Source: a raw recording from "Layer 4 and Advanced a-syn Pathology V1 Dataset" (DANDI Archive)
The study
Alpha-synuclein preformed fibrils (PFFs), which seed Lewy-like aggregates, were injected into mouse primary visual cortex (V1). Neuronal calcium was then imaged in vivo to follow layer 4 activity at 3-6 months and, in another mouse line, activity at an advanced stage (11-13 months).

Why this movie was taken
It is one of many runs, some spontaneous and some with visual stimulation. This is a spontaneous run in a live Scnn1a-Cre:GCaMP8s mouse, 4 months after injection; the file does not say whether this mouse got fibrils or was a control. GCaMP8s, mainly in layer 4 excitatory neurons, brightens when they fire and does not label aggregates. Left: two-photon fluorescence, fixed contrast. Right: same field, dF/F above each pixel's 30th percentile in this clip, 0% (black) to +146% (white); fine speckle is noise, embossed edges are tissue motion. The clip is a 59.6 s excerpt (raw frames 194-793 of 3000, 10 Hz), 4 raw frames averaged per movie frame (0.4 s), smoothed and rigidly aligned (largest shift 6 px); bleaching not corrected. Clip time starts at 0 s, not at the run's start. Spatial scale not recorded; the picture may be rotated or mirrored. No stimulus is listed.

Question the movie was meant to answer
What spontaneous calcium activity, if any, do the labelled V1 neurons show, in which cells, when, and how coordinated is it?

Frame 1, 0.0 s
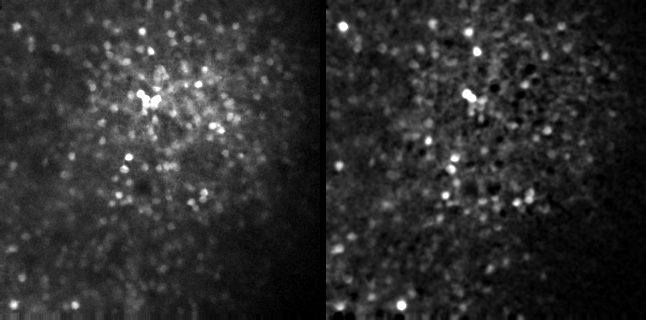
This is the input layer of mouse primary visual cortex in a living animal. Layer 4 excitatory neurons receive visual input from the thalamus, excite one another locally and pass activity mainly to layer 2/3, while unlabelled inhibitory cells restrain them. When one fires, calcium enters through voltage-gated channels and GCaMP8s brightens, then fades over some hundreds of milliseconds as calcium is cleared, so each 0.4 s frame blends spikes into a summed signal. With no stimulus listed, firing should come from ongoing network activity and behavioural state. Fibril-seeded synuclein could alter that excitability, but this mouse's treatment is unknown and aggregates are invisible here.

The population is already active. About 40 somata, scattered among many dim ones, stand clearly above their own baselines, including a tight cluster near the centre of the labelled patch and several cells below it. The signal between somata is also raised across the field, by roughly a quarter, which could be shared activity in neurites and out-of-focus cells. Dark, soma-sized spots are then probably quiet cells seen against raised surroundings. Raw brightness alone is a poor guide: within the cluster, two adjoining somata show strong dF/F while an equally bright neighbour is only modestly raised, so its resting fluorescence is probably high. One frame cannot show whether the active cells fire together.

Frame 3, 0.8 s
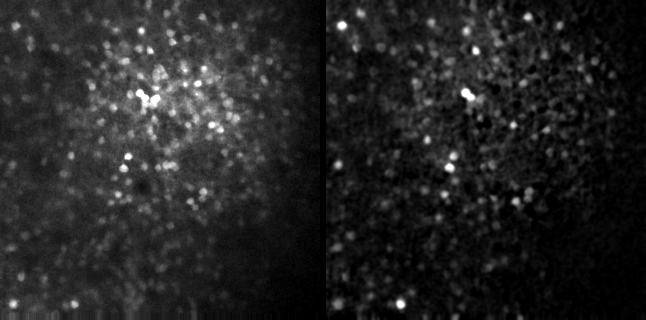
Layer 4 is quieting overall, while individual neurons follow their own courses. The diffuse signal between somata falls by almost half over these 0.8 s, most clearly below the labelled patch, and several cells dim with it, including some at the left edge and among those below the central cluster. This probably reflects calcium clearing from neurites and out-of-focus somata after shared activity that began before the clip. The tissue hardly moves sideways, though a small depth shift could also lower the diffuse signal.

Neighbouring cells diverge, which a uniform shift would not explain. Of two adjacent neurons below the cluster, the upper one fades while the lower one stays strong. The two active cluster somata also remain high, which with GCaMP8s suggests continued spiking or slow clearance after a burst. A neuron near the top of the patch brightens by 0.4 s and stays raised.

Many dark soma-sized spots fade as the signal around them falls, as expected of quiet cells losing their contrast with active surroundings. A few just right of the cluster stay dark, so those neurons are probably still silent.

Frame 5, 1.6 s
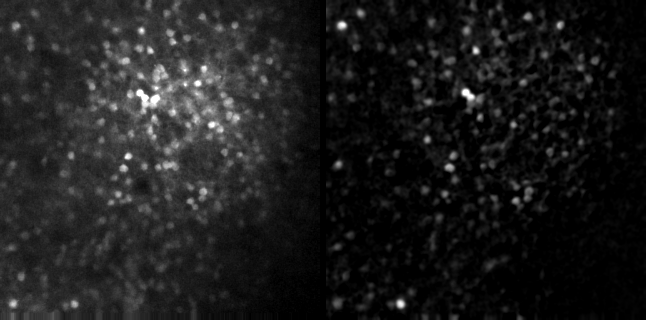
Layer 4 continues to quiet, and more of its active neurons are now losing calcium. The lower neuron of the adjacent pair below the cluster, still strong at 0.8 s, dims step by step through 1.2 and 1.6 s, following its upper neighbour down with a delay. That smooth decline probably means its spiking slowed or stopped and calcium is being cleared. The signal between somata also sinks further, to about 5% above its baseline, especially left of and below the labelled patch, consistent with less activity in local neurites and out-of-focus cells.

The decline is not uniform. The two cluster neurons remain at or near the top of the dF/F scale, where a modest fall would be hidden, and the bright cells near the left and lower edges also persist. One neuron near the upper right of the patch brightens while others fade. Shared network drive may be waning, with individual cells keeping their own timing. The tissue holds its sideways position through this fall, which favours quieter neurites over motion, although a small depth shift remains possible.

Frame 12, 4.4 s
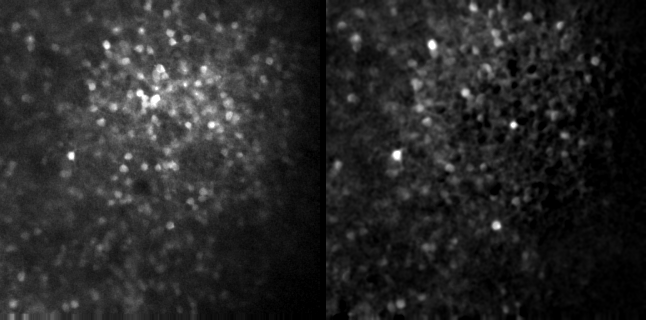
Layer 4 activity passes from one sparse set of neurons to another, then lifts broadly. The two cluster neurons that had stayed near the top of the scale lose calcium, clearly by 2.4 s and one more completely than the other. The strong cell at the lower edge also fades, probably as its spiking slows and calcium is cleared.

Meanwhile, new neurons switch on at different times. One at the patch's upper left is bright by 3.2 s and stays high. One at its left margin rises faintly at 3.6 s, then steeply through 4.4 s, and one below the patch and a small cell right of the cluster become strong only at 4.4 s. These rises are confined to single somata, so they probably reflect spike bursts rather than motion. The upper-left neuron leads by more than a second, so this is not one synchronous volley, but the later three climb together.

The signal between somata dips at 3.6 s, then rises by almost 20 points in 0.8 s, most on the left. The tissue holds its sideways position, so shared activity in neurites is likelier than motion. Quiet somata on the right stand out dark against it.

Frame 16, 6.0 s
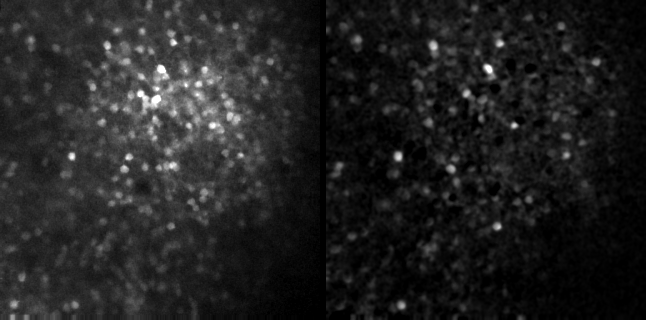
Layer 4 keeps handing activity to new neurons while those that led at 4.4 s wind down. The neuron just above the central cluster, only modestly raised at 4.4 s, jumps at 4.8 s and stays near the top of the scale to 6.0 s, probably through sustained spiking. A second neuron, nearer the patch's upper edge, brightens in the same 0.4 s step, peaks around 5.2 s, then eases. Their near-matching onsets could reflect shared input, but two cells among many could also coincide by chance.

The upper-left and left-margin neurons decline over more than a second, as do the small cell right of the cluster and the one below the patch. All remain above baseline. That is slow for GCaMP8s after a single brief burst, so tapering spiking probably prolongs the fall.

The signal between somata sinks on the left, to about half its 4.4 s height, but hardly changes on the right, where many dark spots fill in. With little sideways movement, such a regional decline fits calcium clearing from local neurites after a shared episode, although a slight change in depth cannot be excluded.

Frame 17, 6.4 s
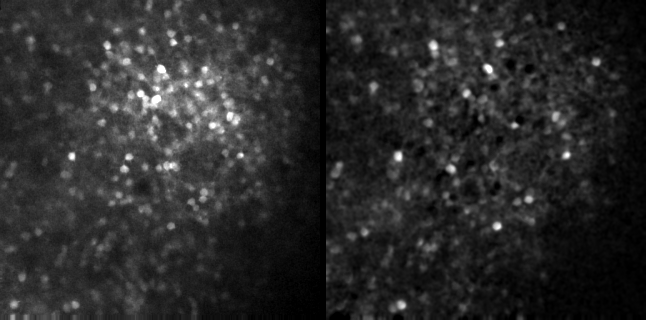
Layer 4 recruits several scattered neurons within one 0.4 s step, the most nearly simultaneous set of rises since 4.4 s. One soma left of the patch and another toward the lower left go from faint to clearly raised, while two near the patch's right side and one below it on the right strengthen. They are not one local cluster, so a brief shared input is plausible, perhaps from the thalamus or recurrent cortical excitation, though chance overlap remains possible.

The left-margin neuron and a bright cell below the patch brighten slightly instead of continuing to fade, probably because new spikes are adding calcium before the last load was cleared. Other cells dim, including one near the upper left corner, so recruitment is selective.

The signal between somata also rises broadly, by about 10 points in this single step, on both sides of the patch. The tissue does not shift sideways, so a brief wave of neurite activity is the likelier cause. In layer 2/3 of mouse V1, too, the calcium signal of neurites fluctuates coherently over 200 µm or more [PMC5519560].

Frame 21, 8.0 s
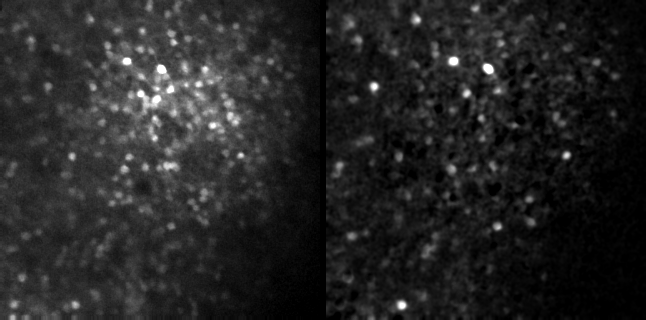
Layer 4 hands activity on again, one neuron at a time. The soma left of the patch, only partly raised at 6.4 s, jumps by 6.8 s and stays strong, as a cell near the lower edge also brightens. A neuron in the upper patch, barely above baseline at 6.8 s, climbs steeply at 7.2 s and nears the top of the scale by 7.6 s, probably through a spike burst that keeps adding calcium. A soma near the upper left builds over 7.2–7.6 s. These staggered onsets show that 6.4 s began a spell of recruitment lasting over a second rather than a single volley.

The left-margin and earlier upper-left neurons fade, probably as spiking tapers. The neuron just above the cluster has stayed high since 4.8 s, far longer than one brief burst would explain, so it is probably still firing.

The signal between somata stays raised, highest on the left at 7.6 s, then drops by 10 points at 8.0 s while the strongest cells hold. The tissue does not jump sideways, so waning neurite activity is the likelier cause, though somata soften slightly and a small depth shift could add to it.

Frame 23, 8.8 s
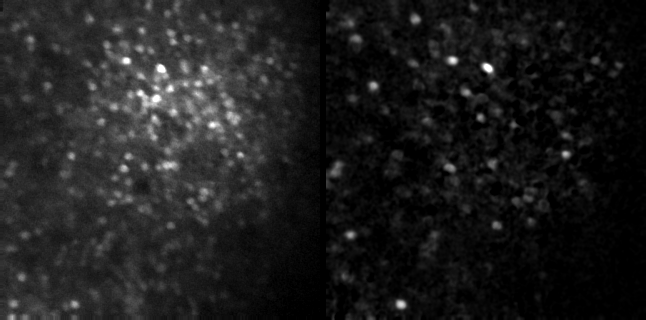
Layer 4 enters a lull: most recently active neurons lose signal, and no newly active soma rises to replace them. The soma left of the patch and the upper-patch neuron that peaked around 7.6 s both hold at 8.4 s, then weaken by 8.8 s, probably as their bursts taper and calcium is cleared. The neuron just above the cluster and the cell near the lower edge stay close to the top of the scale, so their firing probably continues, although a modest decline could be hidden there. These unequal courses suggest that each neuron's own spiking still matters within the general quieting.

Part of the quieting is probably not neuronal. Coarse texture sweeps across the right side at 8.4 s, and by 8.8 s several somata look smeared or ring-like. One constantly bright cluster cell also dims sharply in raw fluorescence despite only modest dF/F beforehand. A focus shift therefore likely exaggerates the drop in both somata and the signal between them.

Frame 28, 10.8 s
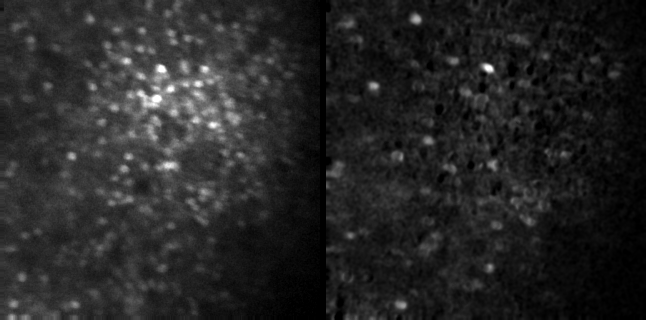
Layer 4 comes out of its lull by recruiting single neurons in turn. A soma at the patch's lower left rises at 9.2 s. A cell well below the patch becomes visible by 9.6 s and clearer by 10.0 s. One left of and below the patch appears at 10.0 s and strengthens at 10.4 s, when another lights beside the lower-left soma. That neighbour keeps rising at 10.8 s as the first fades. This staggering, even between neighbours, fits cell-specific firing better than a shared volley.

The neuron just above the cluster stays near the top of the scale, so it is probably still firing, while the lower-edge cell and upper-patch neuron dim. The upper-left-edge and left-of-patch neurons rebrighten around 10.0 s, and a cluster cell's raw fluorescence recovers by 9.6 s, supporting a focus contribution to the lull.

At 10.8 s the tissue shifts sideways, probably because the animal moves: somata blur and many dark, paired spots appear as the signal between somata rises by about 10 points. Motion explains the paired spots. A brief burst of neurite activity accompanying the movement could still contribute to the broad rise, and this frame cannot separate the two.

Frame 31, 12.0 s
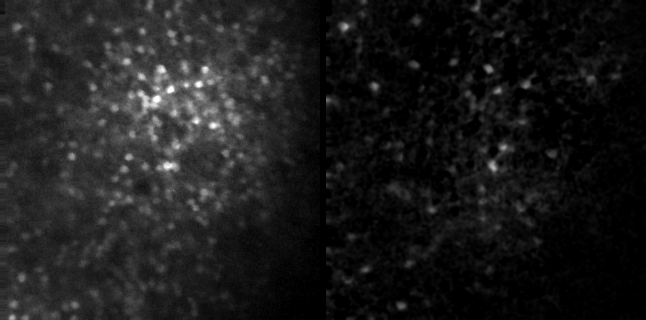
Layer 4 loses its most persistent active neuron as a few others rise. The neuron just above the central cluster, near the top of the scale since 4.8 s, starts to fade by 11.6 s and is clearly weaker at 12.0 s, probably because its long firing episode is ending and calcium is being cleared. The upper-left neuron and the lower-left neighbours also decline, so the handover continues.

A cluster soma below the fading neuron appears at 11.2 s, as does a neuron to its right by 11.6 s. A cell at the upper-left edge brightens by 11.6 s and more by 12.0 s. Below the cluster, one raised neuron persists and a close neighbour joins it only at 12.0 s, so even adjacent cells start at different times.

The tissue stays displaced sideways throughout, most at 11.6 s, and several right-sided somata brighten for only one frame, so motion mixes with activity here. Yet at 11.2 s somata are sharp again while the signal between them is still raised; it falls only at 11.6–12.0 s. Blur alone therefore does not explain the broad rise, and movement-linked neurite activity remains possible.

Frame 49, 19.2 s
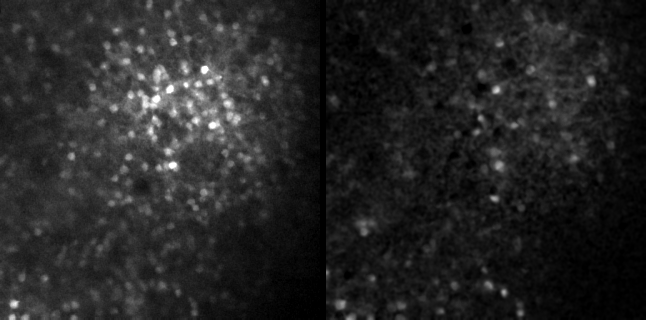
Layer 4 recruits a small, scattered ensemble that lasts several seconds, the clearest overlapping activity so far. Between 13.2 and 14.4 s, three separated neurons reach the top of the dF/F scale: one at the patch's right margin, already rising by 12.8 s, one right of the cluster, and one below and left of it; the last two jump in the same step, at 13.6 s. Their somata also brighten in raw fluorescence while unlike neighbours stay dim, so firing is likelier than motion. Shared input is plausible, but chance overlap is not excluded.

The cluster soma that rose near 11.2 s reaches full strength only by 15.6 s, with another beside it. The ensemble then unwinds unequally: the first two cluster-flanking neurons fade by 18.0 s, while the right-margin and cluster somata weaken later, probably reflecting different spike trains.

By 18.0 s, a neuron below the cluster switches on beside the one active at 12.0 s, and lower-edge cells are raised by 19.2 s. The signal between somata sinks to a trough at 17.6 s, rebounds in one step, then swells around the upper right at 19.2 s. The tissue is still and sharp by then, so local neurite activity is the likelier cause.

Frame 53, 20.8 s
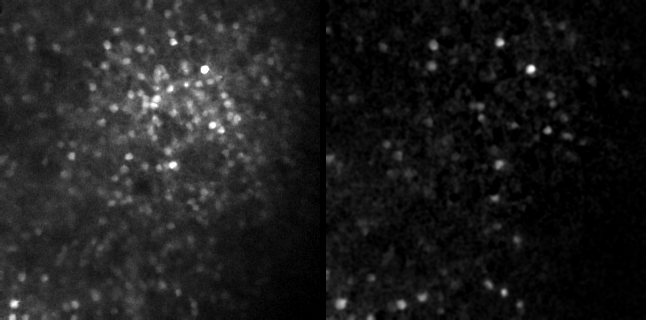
Layer 4 recruits another scattered set of neurons as the earlier ensemble finishes unwinding. A neuron in the upper right of the patch, faint at 19.2 s and slightly higher at 19.6 s, jumps to near the top of the dF/F scale at 20.0 s, probably through a strong spike burst. A cell near the patch's top brightens in the same step, and a small one on its right goes from faint to strong. Shared input could link them, but others differ: two lower-edge cells are raised by 19.6 s, while a pair at the upper left builds until 20.8 s.

The right-margin neuron and the persistent cluster soma fade stepwise, fitting tapering spikes and calcium clearance; the neuron below the cluster dips but stays active.

The signal between somata is raised on the right at 19.6 s, around the very neurons that fire next, then declines over about 1.2 s while the strongest somata hold. The tissue does not shift sideways, so this is probably a brief burst in local neurites, as input or recurrent excitation reaches that side of the patch first; a slight depth change remains possible.

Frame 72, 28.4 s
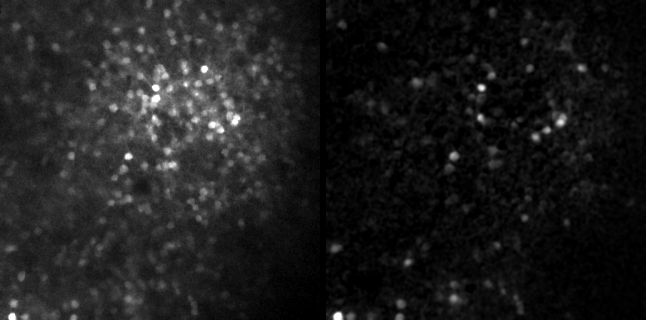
Layer 4 passes through a sparse phase, then recruits a new set of neurons, several of them close neighbours. The upper-right neuron stays near the top of the dF/F scale through 23.6 s and then fades, probably as a prolonged spike train tapers. The neuron below the cluster drops between 22.0 and 23.2 s, just as one right of the cluster flares; it was part of the 13.6 s ensemble, so it has fired again. That flare too largely decays by 26.0 s. Few somata are strong then.

By 27.2 s, a neuron at the cluster's upper edge has jumped to the top of the scale, and one in the lower-left corner has also brightened strongly. A short row of somata at the patch's right side rises by 27.2 s and strengthens by 28.4 s; one of these was already raised around 20.8 s, so it has probably fired again. Their proximity makes shared local input plausible.

The tissue shifts sideways at 21.6–24 s, so motion contributes to the embossed texture and to a diffuse rise on the lower right, greatest near 23.6 s. By 25–26 s it is still and somata are sharp, so the sparse phase is largely real.

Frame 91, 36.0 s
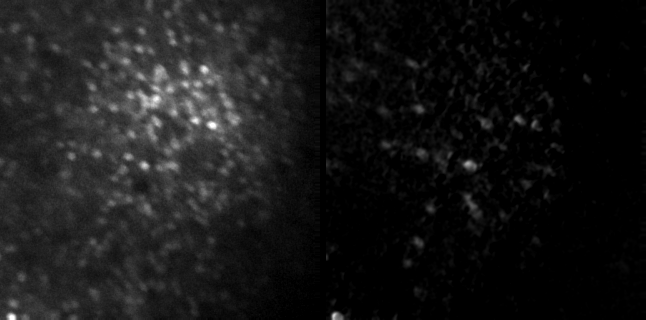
Layer 4 lets its clustered activity at 28.4 s run down into a real lull, with only a few new neurons taking over. The neuron at the cluster's upper edge weakens by 29.6 s and is nearly gone by 32.0 s. In the short row at the patch's right side, two neurons fade over 29.2–30.8 s while a third between them and the margin lingers past 31 s, probably as bursts end at different times and calcium is cleared. Their overlap keeps common local input plausible but does not establish it.

Below and left of the cluster, one neuron peaks at 29.6 s and then declines. Its close neighbour appears by 32.0 s, as the first fades, and stays raised through 36.0 s. Adjacent cells therefore again keep different timing. Around 31–33 s hardly any other soma is strong although the tissue is still. The neuron right of the cluster that flared at 23 s fires again by 34.8 s and is weaker at 36.0 s.

At 36.0 s the tissue jumps sideways: somata stretch along one oblique direction and dF/F falls across much of the right and lower field. Motion probably explains much of that final loss, so it cannot be read as silencing.

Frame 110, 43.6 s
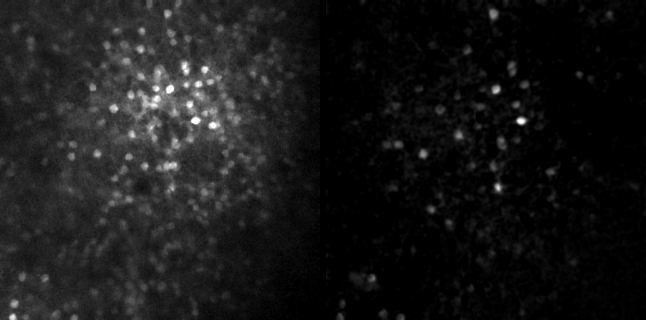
Layer 4 goes from a motion-obscured lull to a newly recruited, scattered ensemble. At 37.2 s somata are fairly sharp, yet few stand above baseline, and the neuron below and left of the cluster that had stayed raised through 36.0 s is gone, so its firing episode has probably ended. At 38.4 s somata smear obliquely, and blur lingers at 40.0 s. The animal probably moved, so the depth of this lull is uncertain.

One neuron left of the cluster brightens at 40.4 s, holds at 40.8 s and then fades by 42.4 s. Three separated neurons, at the cluster, to its right and to its lower left, start rising in the same step at 41.6 s and are strong by 42.4 s; their raw fluorescence rises too. By 43.6 s the right one has strengthened while the other two ease, and neurons below the cluster and at the top of the field join.

The shared onset makes common input plausible, and the unequal courses in sharp frames point to separate spike trains afterwards. Two of the three also took part in the 13–16 s ensemble, which could reflect a recurring group or chance. Refocusing may exaggerate the contrast with the lull.

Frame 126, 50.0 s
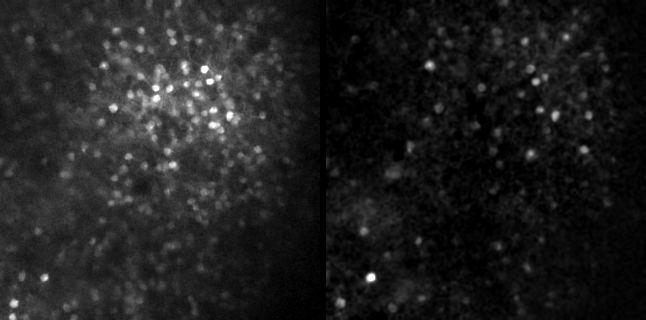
Layer 4 lets the 43.6 s ensemble wind down, then builds a different scattered set. The cluster neuron holds through 44.8 s while the one to its right is already weakening. Both are dim by 45.6 s and nearly lost by 46.8 s, probably as their spike trains end and calcium is cleared. A neuron below the cluster strengthens over the same period, peaks around 46.8 s and is gone by 48.0 s.

A lower-left neuron climbs from 44.4 s, is strong by 45.6 s and remains so through 50.0 s, suggesting sustained or repeated firing. Another, in the patch's upper right, appears by 46.8 s and persists, while an upper-left one builds from 46.8 to 50.0 s. By 50.0 s, two right-sided neurons have newly brightened and one already faintly raised has strengthened. Shared late input is plausible, but the set as a whole assembled over seconds.

The signal between somata sinks to its lowest around 45 s, rises broadly at 46.8 s, most in the lower left, sinks again and rises by 50.0 s. The tissue keeps its sideways position throughout and somata mostly stay sharp, so these slow swings probably reflect activity in neurites and out-of-focus cells rather than motion.

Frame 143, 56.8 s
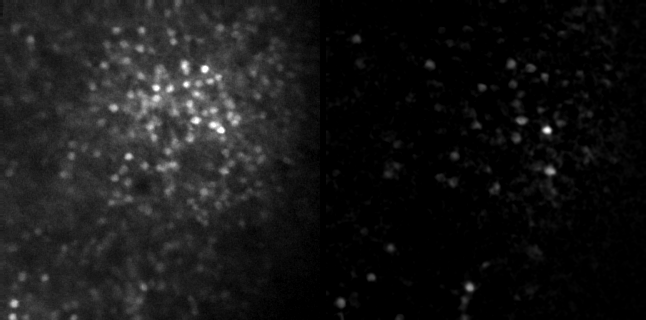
Layer 4 activity shifts among close neighbours at the patch's right side as the 50.0 s ensemble winds down. The neuron strong there at 50.0 and 51.2 s weakens by 52.4 s. A second, just below and left of it and only faint until then, jumps at 52.8 s and reaches the top of the dF/F scale by 54.4 s. An adjoining soma, barely detectable at 52.4 s, jumps at 53.6 s as the first partly rebrightens, so all three overlap near 54 s. The brightest also rises in raw fluorescence, so a strong spike train is likelier than motion. Shared local input is possible, but different onsets and durations show that these neighbours do not fire as one.

Elsewhere, a neuron below and left of the cluster appears by 52.0 s, then fades slowly. The upper-left neuron holds through 55.6 s, outlasting the lower-left one, which declines from 53.6 s.

At 56.8 s, a right-sided soma below the trio and one near the lower edge are strong against a broad loss of signal. The tissue has shifted sideways since 56.4 s and raw fluorescence softens, so motion probably exaggerates this final quieting.

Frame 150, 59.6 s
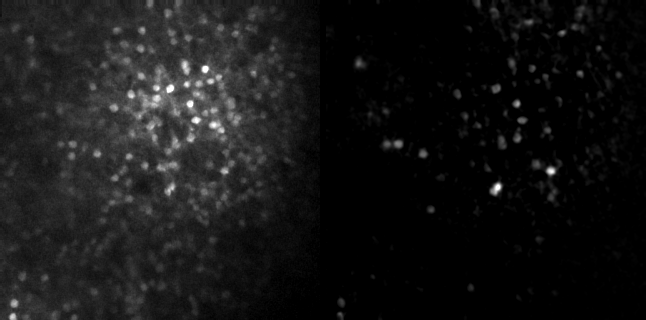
Layer 4 ends the clip by handing activity to another scattered set. The right-side neuron strongest at 56.8 s fades from 57.2 s, probably as its spike train tapers. A neuron to its left, right of the cluster, jumps by 57.2 s, eases and stays raised; it has now been active in five separate episodes, the clearest repeated firing here. The soma below the right-side neuron stays strong, so it is probably still firing, but the lower-edge cell dims away.

Two adjoining somata below the cluster rise from 57.6 s and are near the top of the dF/F scale by 59.6 s. Two cluster neurons build more gradually. Left of the patch, three neurons join in turn: one is clear by 58.8 s, the next by 59.2 s and the outermost at 59.6 s. Raw fluorescence rises in these recruits, so firing is likelier than motion. The tissue is displaced sideways until the last frames, so the right-sided diffuse swell at 57.6–58.8 s stays ambiguous.

Across the clip, somatic activity is staggered, with partial overlap but no population-wide volley, while the signal between somata shows broad swings that often occur in still tissue. Whether fibrils shaped either cannot be judged here.

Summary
Layer 4 excitatory neurons receive thalamic input, excite one another and are restrained by unlabelled inhibitory cells. Spikes let calcium in, so GCaMP8s brightens, then fades as calcium is cleared. With no stimulus listed, this population stayed active for the whole minute, with quieter spells. About 40 scattered somata were strongly raised at 0 s, then many faded by 2.4 s. Activity then passed between small sets of neurons. One above the central cluster stayed strong from 4.8 s until it faded from 11.6–12.0 s. A scattered ensemble overlapped at 13.6–16 s and unwound unequally. Others formed around 20, 27–28, 42–44 and 50 s; at 31–33 s few cells were strong although the tissue was still. Neighbours on the right switched on at different times but overlapped near 54 s, and two adjoining cells below the cluster rose together from 57.6 s. The signal between somata swung broadly, notably at 0–2, 4–8, 18–20 and 45–50 s, mostly without sideways movement, so shared neurite and out-of-focus activity is its likelier source; depth shifts cannot be excluded. Tissue motion marred 10.8–13, 21.6–24, 36–40 and 56.4–59 s, and blur also affects 8.8 s. Resting fluorescence fell about 13% by 40–50 s, then partly recovered, so the darker later field does not by itself prove declining activity.

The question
The movie answers this partly. It clearly shows spontaneous, soma-confined calcium transients in scattered labelled neurons, supported by raw-fluorescence rises. Some neurons fire repeatedly: one right of the cluster is active near 14, 23, 35, 43 and 57 s. Coordination is weak between somata and stronger in the signal around them. Somatic correlations average well below 0.2 even for close neighbours and about 0.1 or less across the field, and bright somata do not switch on together more often than shuffled timing predicts. Yet small sets do overlap (13.6–16, 20, 27–29, 42–44 s), and the diffuse signal rises by 10 points or more within 0.4 s at 4.4, 6.4 and 18.0 s. This resembles layer 2/3 of V1, where neurite signals are coherent over at least 200 µm while cells are far less correlated [PMC5519560]. Averaging to 0.4 s hides fine synchrony and spike timing. The clip cannot show any fibril effect, because treatment is unknown and there is no comparison.

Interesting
First, a few neurons stay active for many seconds, notably the one above the cluster (4.8–11.6 s) and one in the lower left (about 45–56 s). This could mean sustained drive or raised excitability; I am confident of the duration, but not of the cause. In another model, striatal fibril seeding raised spontaneous firing and synchrony in layer 2/3 of somatosensory cortex [PMC8643497], so the comparison is worth making here: spike inference from full-rate data in fibril-injected and control mice.

Second, broad swings in the signal between somata are often regional (left at 4.4 s, upper right at 19.2–19.6 s, lower left at 46.8 s) and precede or accompany firing of nearby cells. They could be local bursts of input or recurrent excitation. Confidence is moderate. Imaging several depths at once, with a calcium-insensitive reference label, would separate them from depth shifts.

Third, three separated neurons start together at 41.6 s, soon after the strongest movement (36–40 s), and two of them belonged to the 13.6–16 s ensemble. Arousal could have recruited a recurring group, but confidence is low: the overlap is not beyond chance here, and in darkness layer 4 excitatory cells responded little to locomotion in one study [PMC5030095]. Recording running and pupil size over many episodes would test it.

